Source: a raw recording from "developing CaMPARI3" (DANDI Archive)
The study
CaMPARI is a fluorescent calcium sensor that violet light converts permanently from green to red while calcium is high. Its fluorescence also dims reversibly on binding calcium. To develop CaMPARI3, the authors expressed CaMPARI1 and candidate variants in mice with viral vectors and compared them by two-photon imaging of the living visual cortex.

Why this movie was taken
It is one of many recordings in that comparison. Mouse phpV18-3 (P60) carries CaMPARI1 variant 18, delivered by retro-orbital injection of a PHP.N-capsid virus. Imaging was at 950 nm, 120 µm deep by the recording's name, during visual stimulation of unstored type and timing. Left: fluorescence (active neurons get darker). Right: same area, fall below each pixel's 85th percentile in noise units (dimming is white). The clip runs 0 to 59.6 s, 150 frames of 12 averaged raw frames, about 0.4 s apart, from the first 1800 of 9640. It is a 172x172 px crop enlarged 2-fold, placed using the authors' traces, so not random. It is smoothed in time and space, with fixed contrast; motion and bleaching are uncorrected. Scale is not recorded. Faint mottle is noise; tissue movement, bleaching, stray light or vessel shadows can also show.

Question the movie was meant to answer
Does this variant's fluorescence change in cortical cells during visual stimulation, and if so where and when?

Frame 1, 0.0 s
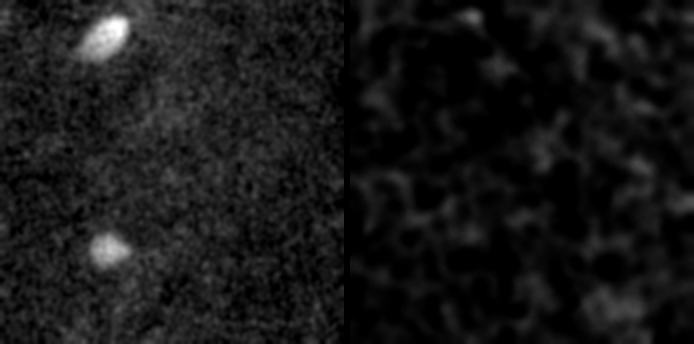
Two cortical cells, probably neurons near the border of layers 1 and 2, are expressing CaMPARI1 variant 18 strongly enough to stand out from a faint background of neuropil and out-of-focus fluorescence. One has an elongated cell body; the other is smaller and more compact. Their isolation suggests that few cells at this depth express the sensor strongly, though the crop was chosen around known traces.

When a neuron fires, voltage-gated channels admit calcium. In CaMPARI, calcium-loaded calmodulin binds its partner peptide, and the resulting shape change dims the chromophore. Permanent green-to-red conversion also needs violet light, and none is described here, so the reversible dimming is what this recording can test. Visually driven spiking should darken a whole soma. The parent CaMPARI1 releases calcium slowly, at about 0.29 per second as purified protein (PMC6202339), so if this variant is similar, brightness should take seconds to return even when pumps and exchangers clear calcium sooner.

At the start, both somata are bright and the dimming map shows no soma-shaped signal over either, so they are near their own upper fluorescence levels, consistent with low calcium. A faint spot at one edge of the elongated cell could be noise or a slight tissue shift. The weak patches elsewhere match no resolved cell and give no evidence of activity.

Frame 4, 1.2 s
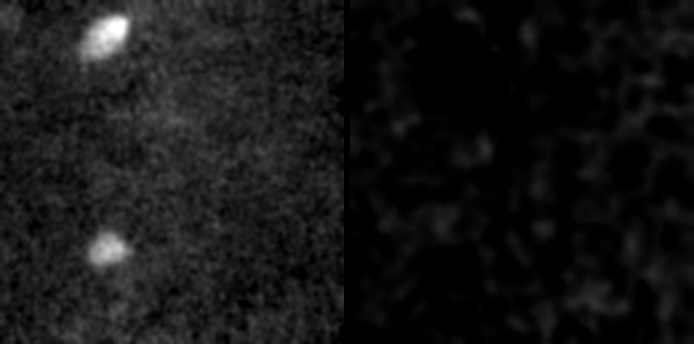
Neither neuron shows a calcium rise over this 1.2 s. Both somata stay bright or brighten by a few percent, and no soma-shaped patch appears over either in the dimming map, so calcium probably stays near rest. That need not mean a calcium-free sensor: parent CaMPARI1 binds calcium with an affinity near 135 nM (PMC6202339), so some of it is probably loaded even in a quiet cell. A burst of spikes large enough for this variant to report should have begun to darken a whole cell body. Single spikes could still go undetected.

The background between the cells brightens slightly while the weak dimming patches fade across most of the field. If biological, this would mean calcium falling in the many fine axons and dendrites of the neuropil as a shared bout of input ended. However, such a broad, faint change could equally come from stray light, a small focus shift or smoothing at the start of the clip, so it is not evidence of a visual response.

The spot at the elongated cell's edge persists but weakens without spreading into the soma, which favours slight tissue displacement over calcium entry.

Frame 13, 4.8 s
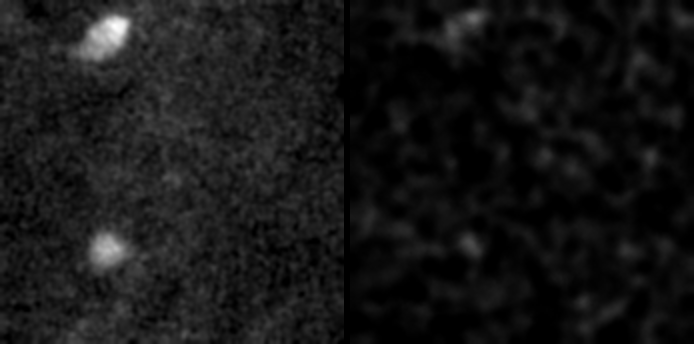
Both neurons dim weakly twice, each time with the neuropil, which suggests a fluctuation they share more than a spike burst in one cell. After allowing for the neuropil around them, the elongated soma falls to about 12% below its upper fluorescence and the compact one to about 7% near 2.8 s. The compact cell recovers fully and the elongated cell partly by 4.0 s, and both fall again, by about 15% and 11%, at 4.8 s. The second dimming covers most of the elongated soma, strongest along its upper side, but only one flank of the compact one.

A bout of synaptic input reaching both cells could raise their calcium a little. Both somata also shift slightly in the same direction, away from the dimmed flanks, but by only one or two percent of a soma width. That could explain edge signals, though not the whole fall in brightness. A small focus change could, and so could blood: GFP, which does not sense calcium, also dims in mouse visual cortex during gratings, probably because blood in overlying vessels absorbs light (PMC12119086). For a sensor that reports calcium by dimming, this would look like activity.

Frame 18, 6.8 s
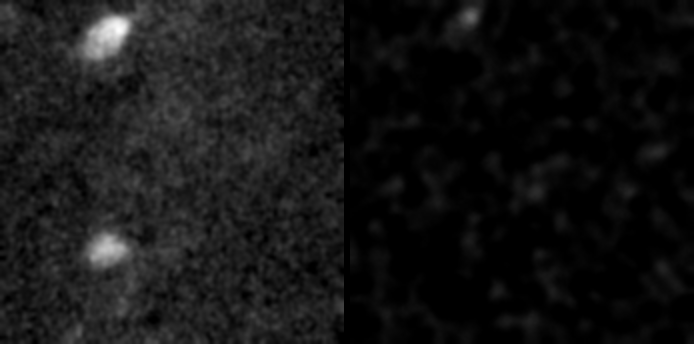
Both neurons regain brightness together after their second weak dimming. The compact cell goes on darkening briefly, to about 14% below its upper level at 5.2 s and so almost as far as its neighbour, then is within about 5% by 6.8 s. The elongated cell brightens more slowly and still sits about 11% low. The neuropil brightens over the same two seconds.

Calcium falling in both cells and in the fine axons and dendrites around them, as a bout of shared input ended, would give this order of events. Recovery over two seconds is plausible for a sensor that releases calcium slowly. Common recovery would also follow a small change in focus or overlying blood volume reversing.

Movement is reshaping the cells at the same time. The compact cell broadens, and from about 5.6 s a faint streak appears below it, possibly a dendrite coming into focus, while the elongated cell's tapered end becomes less distinct. A slight focus shift is therefore likely to contribute, and neither cell shows activity of its own.

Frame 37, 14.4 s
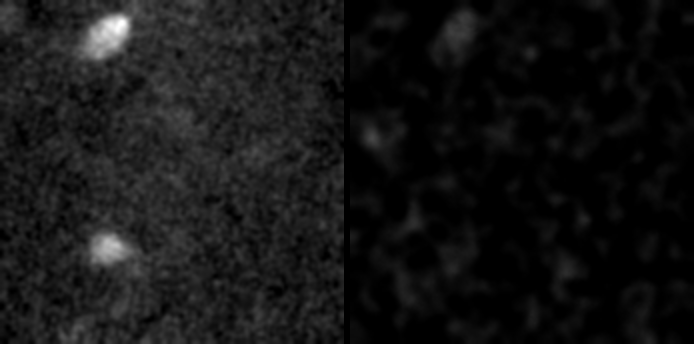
The elongated neuron now gives its first dimming that fills the whole soma, which is how a modest spike-driven calcium rise should look, but the compact neuron dims with it. From about 8 to 12 s both cells and the neuropil stay near their upper fluorescence, consistent with low calcium. By 13.2 s the elongated soma has lost about 20%, most at the edge that flickered before, and by 14.4 s it has partly recovered. The compact soma loses about 12% at 12.8 s and stays near 10% low, with dimming over most of its body, although its lower brightness makes this look faint in the map.

The neuropil dims at the same time. In mouse visual cortex, neuropil responses to gratings are more reliable than those of nearby cells (PMC5519560), so a visual or arousal-related volley could raise calcium in neuropil and both somata together. A small focus, light or blood-volume change would also darken everything. The cell outlines shift little, so sideways movement explains this less well. This is a candidate shared response, not a demonstrated one.

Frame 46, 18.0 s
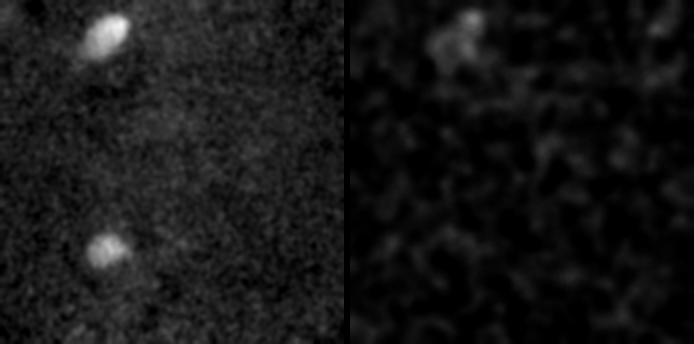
The two neurons briefly part company, then begin dimming together again. The elongated neuron recovers from about 15% to 11% below its upper level by 15.2 s, while the compact neuron darkens again to about 15%, before returning fully by 16.8 s. Each cell may therefore have some activity of its own, since a shared loss of light should not run in opposite directions. Small focus shifts acting differently on two cell bodies could still do it, and the compact cell's signal is noisier.

The elongated neuron never quite regains its upper fluorescence. It is still about 11% low at 16.8 s, when the neuropil is back near its upper level, so a little calcium or an incompletely recovered sensor may remain.

From 17.6 s both somata and the neuropil dim once more, and by 18.0 s the elongated soma is about 18% low, with dimming over most of it, and the compact one about 8%. Shared synaptic drive could do this, but so could a small change in focus, light or blood volume. Without stimulus times, neither cycle can be called visual.

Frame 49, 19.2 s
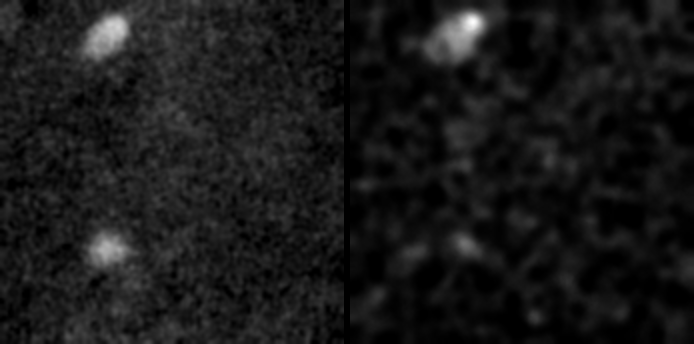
The elongated neuron now shows the most convincing calcium rise so far, and the compact neuron is dimming with it. The elongated soma darkens steadily, from about 18% to 30% below its upper level between 18.0 and 19.2 s, and the dimming fills the whole cell body. Calcium entering over a train of spikes would spread through the cytosol and load more sensor as it accumulated, although slow binding and temporal smoothing could stretch a sharper onset. Dimming is still growing, so there is no recovery to judge yet.

The compact soma's dimming doubles over the same time, from about 8% to 17%, and is strongest inside the cell body, although an arc also extends beyond it as its outline broadens. The neuropil is meanwhile close to its dimmest level so far. Its faintness in the map does not exclude a common cause, because a given fractional loss of light is less visible in dim neuropil than in a bright soma.

The strongest dimming lies at the end of the elongated soma that flickered before, where slight displacement may add to it. Shared input, or a shared loss of light, must therefore be set beside spiking peculiar to one cell.

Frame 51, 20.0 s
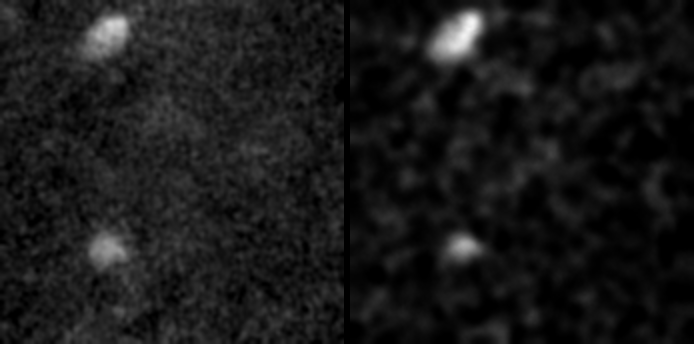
The elongated neuron's probable calcium rise is still building, and the compact neuron has joined it. Dimming in the elongated soma reaches about 35% below its upper level at 20.0 s and spreads from one end to become even along the cell. Calcium would do this as continued spiking let it accumulate through the cytosol, whereas sideways displacement would favour one edge. The compact soma falls faster over the same 0.8 s, from about 17% to 29%, and dimming now fills its body, strongest at the centre.

The neuropil no longer follows. It is dimmest at 19.6 s and then begins to brighten while both somata go on darkening, so a general loss of light or a change in overlying blood cannot easily explain this stage. Shared synaptic drive, visual or arousal-related, could recruit both neurons, with the compact one's steepest fall coming slightly later.

A focus shift remains possible, because small bright somata lose more signal than diffuse neuropil when tissue moves in depth. However, both cell bodies keep nearly the same apparent size, which gives that no support. No recovery has begun.

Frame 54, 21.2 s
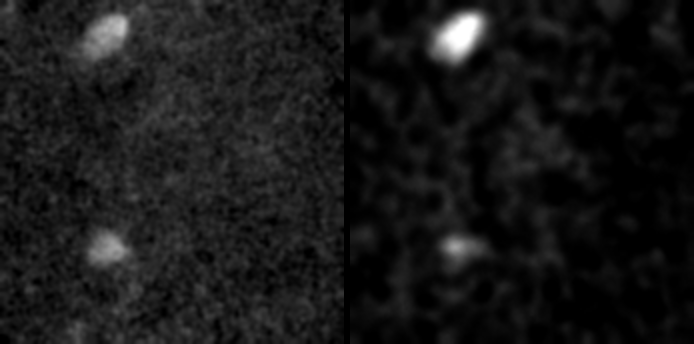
Both neurons reach the peak of their probable calcium rise and begin to turn back. The compact soma is darkest at 20.4 s, about 30% below its upper level, and the elongated soma at 20.8 s, about 41% below, having darkened for more than three seconds. By 21.2 s the compact cell has regained a few percent and the elongated cell has stopped falling. A train of spikes admitting calcium faster than pumps and exchangers remove it could produce so gradual a fall, though slow sensor kinetics and smoothing could stretch a shorter burst. The map tops out over part of the elongated soma's centre, but the fluorescence itself shows a peak, not a long plateau.

Dimming fills each soma and is strongest inside it, so movement at the edges is a poor explanation for either cell. The neuropil is brightening while both remain dark, and neither soma broadens as if defocused. A focus change is not fully excluded, because the texture of the neuropil differs slightly from its usual pattern here.

The simplest reading is joint recruitment by common input, with the elongated cell responding more strongly or for longer.

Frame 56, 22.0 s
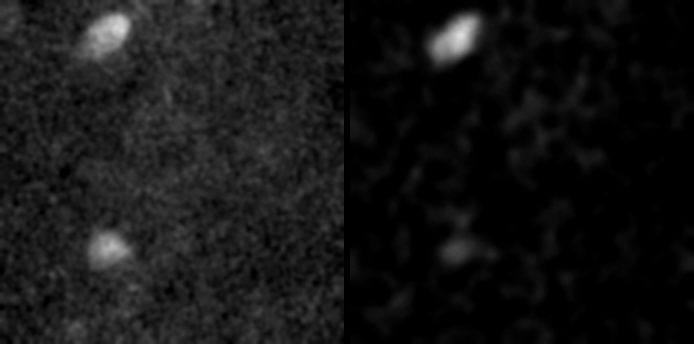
Both neurons are recovering, probably because their spiking has slowed or stopped and the sensor is releasing calcium as pumps and exchangers lower it. The elongated soma rises from about 40% to 32% below its upper level between 21.2 and 22.0 s, and the compact soma from about 25% to 18%. The parent sensor releases calcium over several seconds (PMC6202339), so the brightness probably lags behind the true fall in calcium.

The elongated cell's blunt, brighter end regains light first, while the tapered end hardly changes. Diffusible calcium should not remain so uneven across one soma, and the cell shifts slightly toward its blunt end at the same time, so movement probably shapes this part of the recovery.

Dimming that filled the somata and is now reversing in place is what a calcium transient should look like, and it argues against bleaching. The neuropil also brightens, so a small shared light or focus change may add to the recovery, or shared input may be ending. The compact cell still holds a soma-filling dimming, so neither neuron is back at rest, and a visual cause remains untested.

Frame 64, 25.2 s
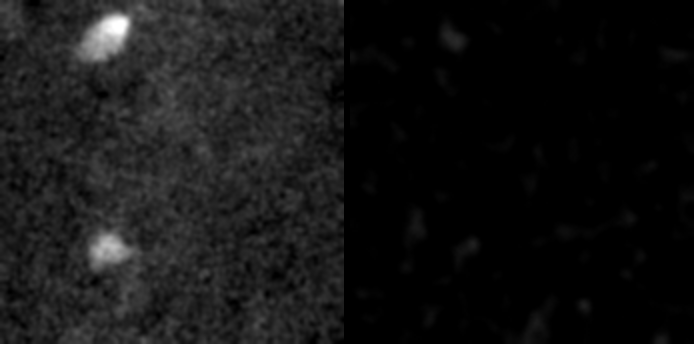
The elongated neuron nearly completes its recovery, ending a probable calcium transient about seven seconds long. Its soma stays about 28% below its upper level from 22.8 to 23.6 s, then climbs quickly to within about 8% at 25.2 s, when only a small spot of dimming remains on one flank. Reversal in place rules out bleaching or permanent photoconversion as the main cause of the darkening.

The pause suggests that a few further spikes held calcium up, or that the slow sensor had yet to release it. The final climb is harder to explain by release alone: the dimming shrinks by more than two-thirds in 1.6 s, whereas the parent sensor's release rate would remove only about a third (PMC6202339). Variant 18 may release calcium faster. The neuropil also brightens between 24.0 and 25.2 s, and the faint streak below the compact cell is again visible, so a focus or shared light change probably sharpened this step.

The compact neuron loses most of its dimming earlier, but stays about 10 to 13% low until the end of the interval. The two cells therefore share the transient but differ in how long it lasts, which suggests more sustained activity in the elongated cell.

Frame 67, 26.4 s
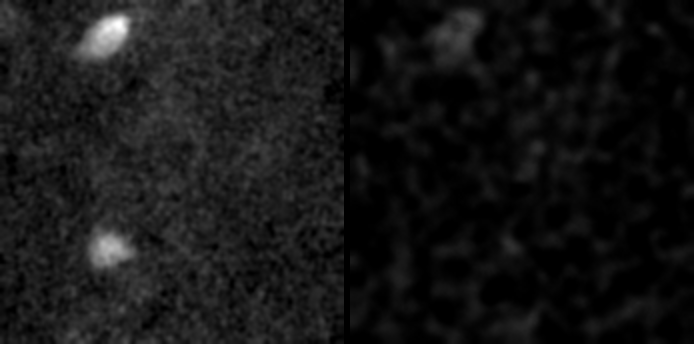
The elongated neuron may be starting another small calcium rise, but the evidence is no better than for its first weak dimming at about 13 s. Its soma is near baseline through 25.6 s, with only the flank spot left. Faint dimming returns at 26.0 s and covers most of the cell body by 26.4 s. A few renewed spikes could do this by letting in enough calcium to load a small fraction of the sensor.

The neuropil dims over the same 0.8 s, in fine mottle across the whole field. Synaptic or arousal-related input could raise calcium in both, but a slight loss of light or focus would also show most clearly in the brightest cell. The compact neuron stays bright with no soma-filling signal, which only weakly favours cell-specific activity because it is dimmer. The transient that began near 18 s started in the same way, so the useful test is whether the soma keeps darkening while the neuropil does not.

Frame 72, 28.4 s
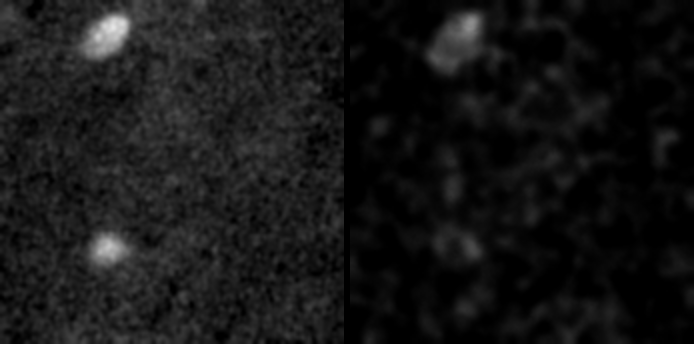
The elongated neuron dims for a second time, but less than before and with company, so a separate calcium rise is only possible. Its soma falls from about 16% to 23% below its upper level between 26.4 and 27.2 s while the neuropil stops darkening, which hints at renewed spiking. The separation is small, and no larger than during its first weak dimming near 13 s. By 28.0 s the soma has regained a few percent as the neuropil brightens, and by 28.4 s both are darkening again.

The compact neuron dims alongside it, from about 8% to 16% over the interval, and continues through the elongated cell's brief recovery. Shared synaptic input could hold calcium slightly raised in both cells and in the neuropil. A small focus, light or blood-volume change could also lower all three.

Movement may shape the details. The compact neuron loses its pointed side and its dimming forms a faint ring at 28.4 s around a less dimmed centre. Calcium filling the cytosol should not leave a spared centre unless the nucleus contains little sensor, so a slight displacement or focus shift is the simpler explanation for the ring. It does not account for the loss of brightness across the cell.

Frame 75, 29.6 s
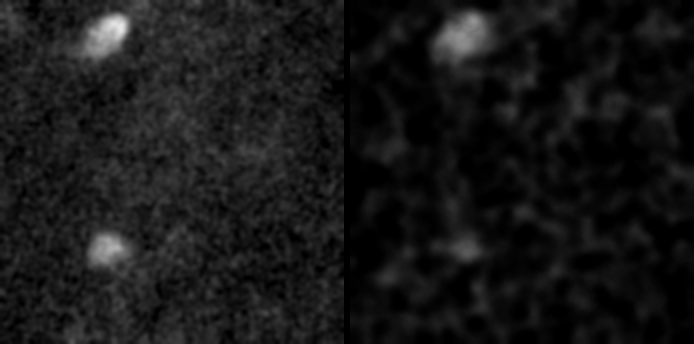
Both neurons and the neuropil dim together, so shared input or a shared loss of light explains this stage better than spiking in the elongated cell alone. Between 28.4 and 29.6 s the elongated soma falls from about 20% to 24% below its upper level and the compact soma from about 16% to 18%, while the neuropil reaches its dimmest level since the large transient. All three are darkest at or near 29.6 s.

The dimming becomes even along the elongated soma, which would suit modest calcium spread through its cytosol. The compact neuron's ring fills in and its centre is now the most strongly dimmed part, so the spared centre was passing. Soma-filling dimming in both cells is what a common volley of synaptic input could produce. It is also what a slight fall in light, a focus shift or more blood overhead would produce, and here neither soma separates from the neuropil as both did near 20.8 s.

The outlines change only slightly, with the elongated soma sliding by a small fraction of its width. Sideways movement is therefore too small to be the main cause. Calcium may be raised in both cells, but only weakly.

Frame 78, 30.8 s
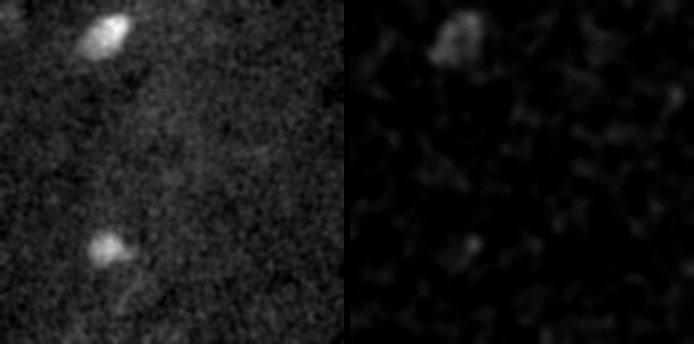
Both neurons and the neuropil recover together from their second, smaller dimming. Between 29.6 and 30.8 s the elongated soma rises from about 24% to 19% below its upper level, the compact soma from about 18% to 12%, and the neuropil regains almost half of its loss. If shared synaptic input had raised calcium, it has weakened and the sensor is slowly releasing what it held. Moderate dimming remains in the elongated soma, so some of its sensor may still be loaded.

Recovery in step across cells and neuropil also suits tissue returning to an earlier focal position, or overlying blood volume falling. The compact neuron regains its pointed side, and the faint streak below it, possibly a dendrite, reappears. In the elongated soma the remaining dimming becomes patchy and is strongest toward the tapered end, which suits slight displacement better than calcium spread through the cytosol.

The compact neuron's dimming map shows only a shrinking spot on one flank by 30.8 s. Its recovery alongside the elongated cell gives no evidence of separate spiking in either.

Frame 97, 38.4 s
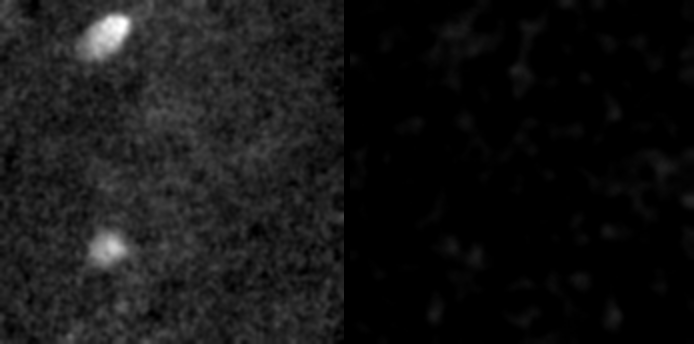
Both neurons recover from the second dimming, dim once more together, and then settle with only small losses. By 32.0 s the elongated soma is about 11% below its upper fluorescence and the compact one about 4%, with little dimming left in either.

At 33.2 s weak dimming again fills the elongated soma, about 18% below its upper level. The compact soma reaches the same depth at 33.6 s, and the neuropil dims with them. The elongated cell has largely recovered by 34.4 s, whereas the compact cell takes until about 35 s. A brief volley of shared input could do this, yet a small change in light, focus or blood volume fits at least as well, because neither soma separates from the neuropil as it did near 20.8 s. I would not count it as a separate response of either neuron.

Both somata then stay about 10% low for several seconds, which could reflect slight residual calcium or a slow drift. By 38.4 s they are within 10% of their upper fluorescence, so bleaching or permanent conversion has cost them little signal.

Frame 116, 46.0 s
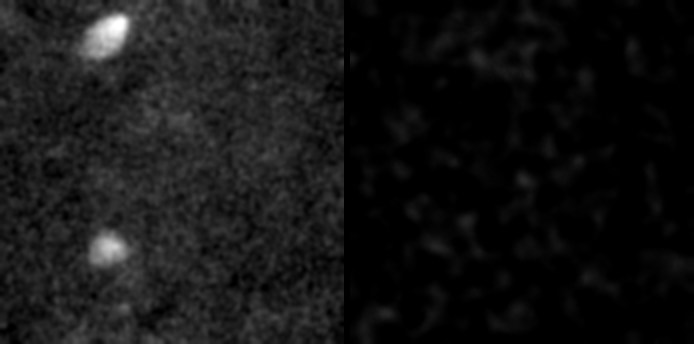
The neurons show only weak dimming that follows the neuropil, and both otherwise remain in a low-calcium state. At 39.6 s the elongated soma is about 13% below its upper fluorescence and the compact soma about 11%, while the neuropil dims too. At 40.8 s the elongated soma is still about 12% low although its neighbour and the neuropil are recovering, as a few spikes might leave it. That is far below the transient near 21 s and gone by 42.4 s.

From 42.4 to 43.6 s both somata and the neuropil are at or near their upper fluorescence. The elongated soma then loses about a tenth of its brightness by 44.8 s as the neuropil dims across the field. The dimming map barely shows this, because it registers only falls below each pixel's 85th percentile and the soma started above that. The compact soma stays bright until about 45.6 s and then darkens by several percent, so the two cells are not locked together.

Distributed synaptic input too weak to cause much spiking could produce such small changes, but so could background light, blood volume or focus. The compact cell's pointed side disappears again by 46.0 s, so slight movement continues.

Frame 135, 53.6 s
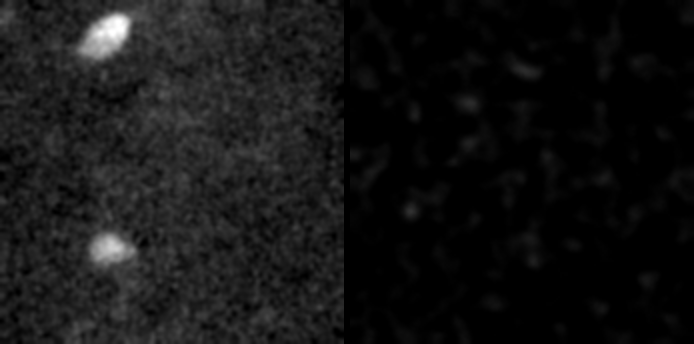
Both neurons dim slightly together at the start of this interval and then stay bright, so neither shows a convincing spike-driven calcium rise. Near 46.8 s the compact soma is about 12% and the elongated soma about 9% below its upper fluorescence, with the neuropil only slightly low, and both are back by 48.4 s. A few spikes in each cell could do this, but the change is no larger than earlier shared fluctuations. From then on both stay close to their upper levels, consistent with calcium near rest.

The neuropil also returns to its upper fluorescence, with almost no dimming at 51.2 s, then dims weakly in scattered patches by 53.6 s. Those patches match no resolved soma, so fluctuating synaptic input is possible but noise or slight focus change fits as well.

The compact neuron's pointed side reappears, rounds off near 51 s and returns, while its soma dims by no more than about 5%. Small outline changes are therefore not enough by themselves to produce deep, soma-filling dimming, which modestly strengthens the calcium reading of the transient near 21 s in both cells, though larger focus shifts remain untested. Without stimulus times, this quiet could reflect a pause, a non-preferred stimulus or spiking too sparse for the sensor to report.

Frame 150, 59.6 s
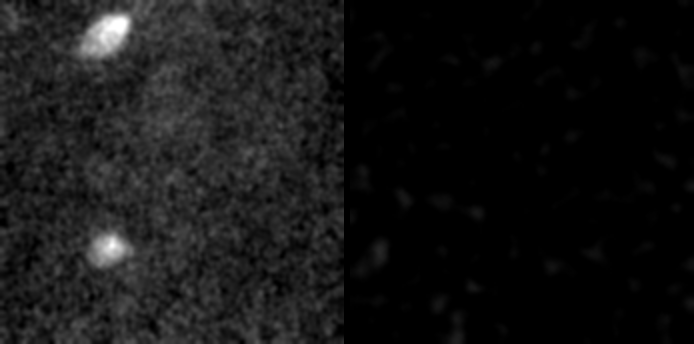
Both neurons end the clip in a low-calcium state, with no sign of a spike burst in these last 6 s. Their somata stay bright and neither fills with dimming. The neuropil dims weakly in scattered patches near 55.6 to 56.8 s and then recovers, which could be fluctuating synaptic input but is no larger than earlier noise or focus drift.

The compact neuron's centre brightens by 59.6 s as its outline rounds. Its sensor could be releasing a little residual calcium, but a small focus shift better explains both changes.

Over the whole minute, the two neurons share one probable calcium transient, at about 18 to 25 s, deeper and longer in the elongated cell than in the compact one. The later dimming, at about 26 to 32 s, follows the neuropil closely and is much less certain. The return of both somata to full brightness shows that the dimming was reversible. The variant therefore probably reports somatic activity here, but without stimulus times a visual cause remains untested.

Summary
Two cortical cells, probably neurons, express the sensor. In CaMPARI, calcium admitted during spiking binds calmodulin, which dims the chromophore; calcium release restores brightness. Through most of the clip both somata dim by 10 to 20% in step with each other and with the neuropil, for example near 5, 13, 29.6 and 33 s. Shared input could do this, but so could changes in focus, light or overlying blood, which dims even calcium-insensitive GFP in mouse visual cortex (PMC12119086).

The clearest probable calcium transient stands above these fluctuations. It begins at about 17.6 s in both cells and peaks near 20.4 s in the compact neuron, about 30% below its upper level, and near 20.8 s in the elongated neuron, about 41% below. The neuropil already brightens from about 19.6 s. The elongated cell holds near 28% until 23.6 s and is almost recovered by 25.2 s. The dimming at 26 to 32 s is smaller, involves both cells and follows the neuropil. Both somata end bright, so neither bleaching nor permanent conversion explains the transient.

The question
The movie answers this partly. Fluorescence does change: both somata darken and largely recover between about 18 and 25 s, shown by weak dimming at 18.0 s, soma-filling dimming at 20.8 s, and full brightness at 59.6 s. Activity in the two cells is favoured over shared light loss because the neuropil recovers first. Its faintness in the map is not itself an argument, since dim tissue shows a given fractional loss poorly. A focus change is not fully excluded, although neither soma broadens.

Whether the response was visual cannot be judged from this clip, because stimulus times are missing. Two cells in a chosen crop cannot show how commonly this variant responds.

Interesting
1. The elongated neuron's dimming grows for about three seconds, pauses, then disappears quickly. Slow growth could reflect a sustained spike train, slow sensor kinetics or both. The last step is faster than the parent sensor's release rate of about 0.29 per second would allow (PMC6202339), so variant 18 may be faster, or focus or light changed too. Confidence is moderate for the time course, low for its cause. Stopped-flow measurement of variant 18, and simultaneous cell-attached recording, would separate these.

2. The two neurons dim together near 20 s, but the compact cell recovers earlier. This could mean common input with different spike counts, cell types or sensor levels. Confidence is moderate for the joint response, low for the reason they differ. Repeated, timed stimuli with motion correction and a calcium-insensitive reference fluorophore would test both.

3. The neuropil may carry a trace of the stimulus. A related study of this sensor used 4 s gratings in eight directions, repeated five times, with 4 or 8 s of grey between them (PMC9871923). Forty cycles of 8 s would last 320 s, and this recording lasts about 321 s. Across this and five other recordings of the dataset, neuropil brightness shares a weak 8 s rhythm with similar timing, and the transient near 20.8 s falls close to the dim part of that cycle. In this clip alone the rhythm is weak, and monitor light or blood volume could also cause it. Confidence is low to moderate; the stimulus log would settle it.

